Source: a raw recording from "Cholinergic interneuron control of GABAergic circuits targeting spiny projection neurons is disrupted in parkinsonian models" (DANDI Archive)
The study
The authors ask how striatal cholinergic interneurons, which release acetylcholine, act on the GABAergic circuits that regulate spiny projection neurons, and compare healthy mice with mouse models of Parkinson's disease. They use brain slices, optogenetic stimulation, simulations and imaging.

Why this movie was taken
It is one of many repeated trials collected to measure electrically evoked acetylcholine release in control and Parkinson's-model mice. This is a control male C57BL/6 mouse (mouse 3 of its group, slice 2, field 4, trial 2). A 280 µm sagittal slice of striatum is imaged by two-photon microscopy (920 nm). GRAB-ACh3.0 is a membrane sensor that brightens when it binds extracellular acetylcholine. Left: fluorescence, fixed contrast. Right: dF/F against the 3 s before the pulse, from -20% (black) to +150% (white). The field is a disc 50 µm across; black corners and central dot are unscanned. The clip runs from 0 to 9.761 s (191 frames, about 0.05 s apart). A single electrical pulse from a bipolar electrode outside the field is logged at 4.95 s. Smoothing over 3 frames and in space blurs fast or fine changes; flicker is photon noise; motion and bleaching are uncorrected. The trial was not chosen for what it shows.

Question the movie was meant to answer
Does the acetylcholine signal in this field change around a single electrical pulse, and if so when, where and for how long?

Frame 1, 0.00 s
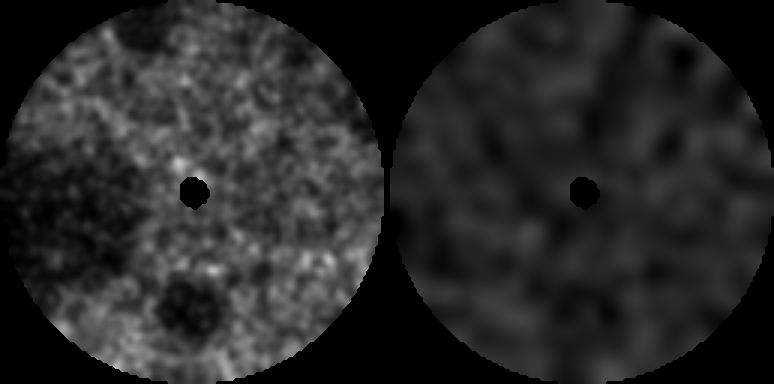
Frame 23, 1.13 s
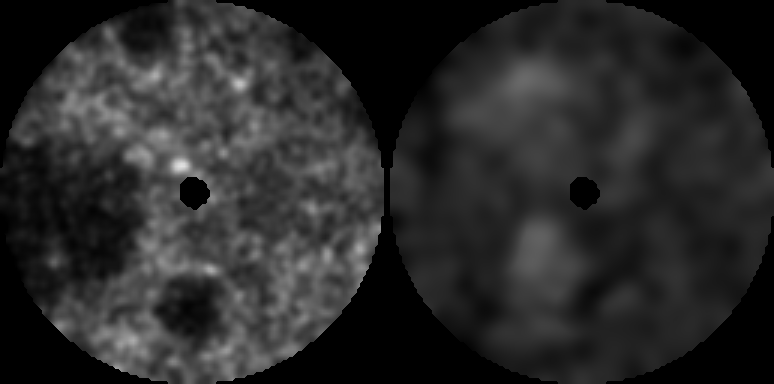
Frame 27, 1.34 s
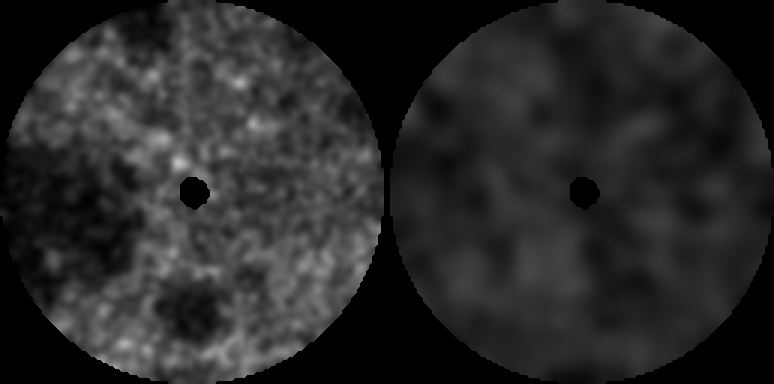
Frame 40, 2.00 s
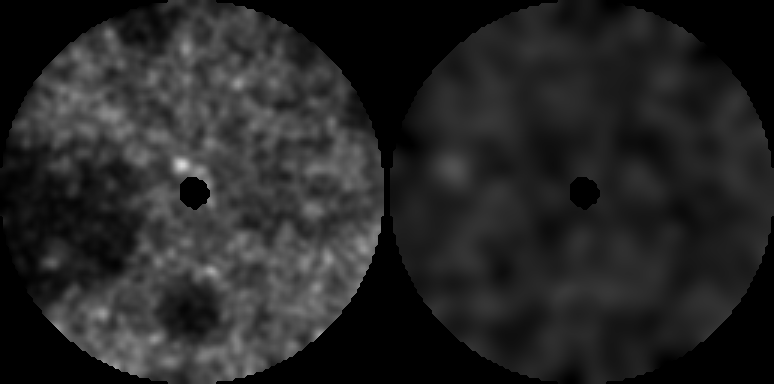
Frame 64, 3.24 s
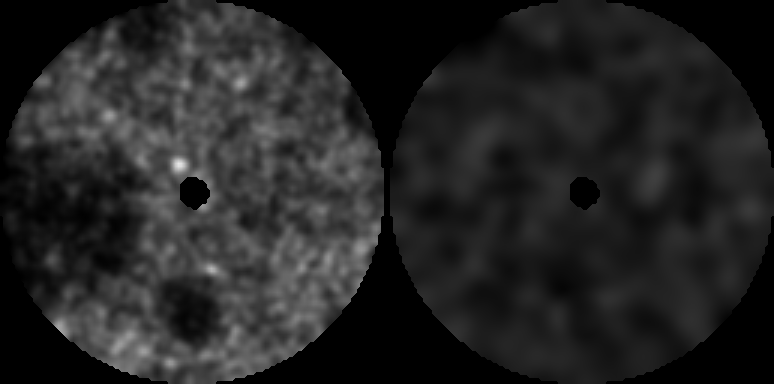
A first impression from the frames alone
Two separate patches of neuropil brighten together almost four seconds before the pulse. Frames: two patches about 10 µm across start to lift at 1.08 s, are clear at 1.13 s (notes: peak about 40-50% dF/F by 1.18 s), and mostly fade by 1.34 s, with only a weak lift between them. Frames 23 and 27 share no data under 3-frame smoothing, so one noisy frame cannot explain both the peak and the residue. Established: cholinergic interneurons fire spontaneously in slices and have dense arbors. Inference: one spike, or a few coincident spikes, releasing acetylcholine at several sites of an arbor. If so, single-trial imaging resolves spontaneous release with a patchy footprint, which bears on whether acetylcholine acts locally or diffusely on GABAergic interneurons. The source is not shown.

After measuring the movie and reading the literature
Unprompted, patchy acetylcholine-sensor flash before the pulse
In one of six brain-slice recordings examined, the acetylcholine sensor lit up briefly in two main patches about 22 µm apart nearly four seconds before any stimulus, most likely spontaneous local release of acetylcholine, although no test of its source was possible.

Striatal cholinergic interneurons fire on their own in slices, but acetylcholine is usually measured as a field average after a shock. In 1 of 6 movies examined, the sensor brightens nearly four seconds before the shock, and only in part of a 50 µm field. What caused it cannot be tested here: there is no tetrodotoxin, insensitive sensor or cell recording.

The observation holds. An upper and a lower neuropil patch rise at frames 22-23, reach about 42% and 38% dF/F at frames 23-24, and fade over roughly 0.2 s. The image did not shift, structure outside the event stayed normal, and inverted data gave no detections. The upper patch decays with the time constant of the evoked response there, 0.13 s; the lower decay is too irregular to compare. The footprint is not inherited from sensor brightness or responsiveness: the patches reach 0.42 and 0.47 of the evoked response, the far right 0.04.

"Two separate patches" needs softening. The trough is real (z 3.2-6.3), but the gap is raised to 0.21-0.27 of evoked and a weak third spot appears at upper right. This is two peaks on a bridge; one optical plane cannot separate distinct sites from one cloud. Smoothing in the clip blurs onset by about a frame and fills some of the gap, but cannot create the event.

No comparable event appears in 0 of 5 other movies. At full size, pasted events were found in 45-48 of 49 trials, but at half size in only 14 of 49, so only large events are excluded. The same movie holds a second, weaker event on the opposite side at 8.32 s. Two detected events in about 51 s of quiet time is far fewer than expected spikes, so most single spikes are either below detection or these were bursts, coincident spikes or close axons. "Spontaneous release" is well supported as inference; "one spike" and "one arbor" are not shown.

The source paper, searched by keyword, discusses only evoked responses in its imaging section and Fig. 7 caption; figures were unavailable. The nearest paper opened, PMC10611775, reports localised spontaneous dopamine events and patchy dopamine release within single interneuron arbors in slices. A review predicts short-range striatal acetylcholine, and an in vivo study finds heterogeneity on a 50 µm grid. What is left as new is one acetylcholine-sensor example in a slice. I rate it a real, modest new case of a known kind, worth a systematic scan of all pre-pulse periods.

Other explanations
1. Photon noise: excluded (<1%) for the event; z 12.9 and 6.6, several frames, zero inverted detections.
2. x-y motion <2%. Brief z motion about 2%: structure outside the event and dark-profile contrast stay normal; no z data.
3. Field-wide release shaped by sensor pattern <3%: far right 0.04 of evoked. A faint wider lift is not excluded.
4. One continuous cloud or out-of-plane source rather than two sites: about 30%. For: gap at 0.21-0.27 of evoked, single plane, irregular edges. Against: trough below both peaks, z 3.2-6.3.
5. Two independent events by chance: about 5%; same-frame onset and rarity speak against it, but rarity is measured only for large events.
6. Non-acetylcholine fluorescence change (metabolic, slice pathology) or stray electrical event: about 5-10%. No insensitive-sensor control; upper decay equals evoked; the real pulse lit the whole field, this did not.

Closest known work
NEAREST, PMC10611775 (opened by keyword): same - mouse striatal slices, two-photon sensor imaging, localised spontaneous events (total events about 1/min, spontaneous plus evoked) and patchy release within a single cholinergic interneuron's arbor; differs - dopamine sensor on dopamine axons; its acetylcholine imaging is in vivo, millimetre-scale waves. Left as new: one comparable example seen with an acetylcholine sensor in a slice.
PMC8878708 (opened by keyword): review/model predicting short-range, short-lived striatal acetylcholine; cites evoked sites in entorhinal stellate cells with ~1 µm spread; no spontaneous striatal slice imaging in passages read. The patches here are about 10 times wider.
PMC12711930 (opened by keyword): heterogeneous striatal acetylcholine in behaving mice, ~50 µm quadrats, iAChSnFR.
PMC11976267 (opened by keyword): interneuron control of dopamine; no matching event in passages read.
PMC7925691 (abstract only): retina, two-photon acetylcholine imaging.
From memory only: electrophysiological detection of spontaneous muscarinic events in striatal neurons with GIRK channels; one search did not return it.

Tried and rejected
First drift script failed on a library argument and was rerun. Propagation to the upper-right spot: it peaks at about frame 24-25, one frame late and weak, so no claim. Spiral scan order as cause of the shape: the evoked response appears at the centre a frame before the rim, so scan timing can matter by up to one frame, but cannot keep the right side dark for several. A lift on the dark profile near 2.0 s (46-47%, SD 13) lies on a dim area and was not pursued. Rarity as strong evidence against single spikes: weakened, because half-size injections were mostly missed.
PROCESSING: 3-frame smoothing can stretch timing by a frame each side and make onsets look shared; spatial smoothing can fill part of the gap and round the patches; averaging frames 23-25 sharpens the map. None can create a many-SD event at one place, and the two panels share raw data, so they are not independent replicates. The clip is the whole trial minus its first frame, so excerpting did not produce it; the event was selected by a reader, not predicted.

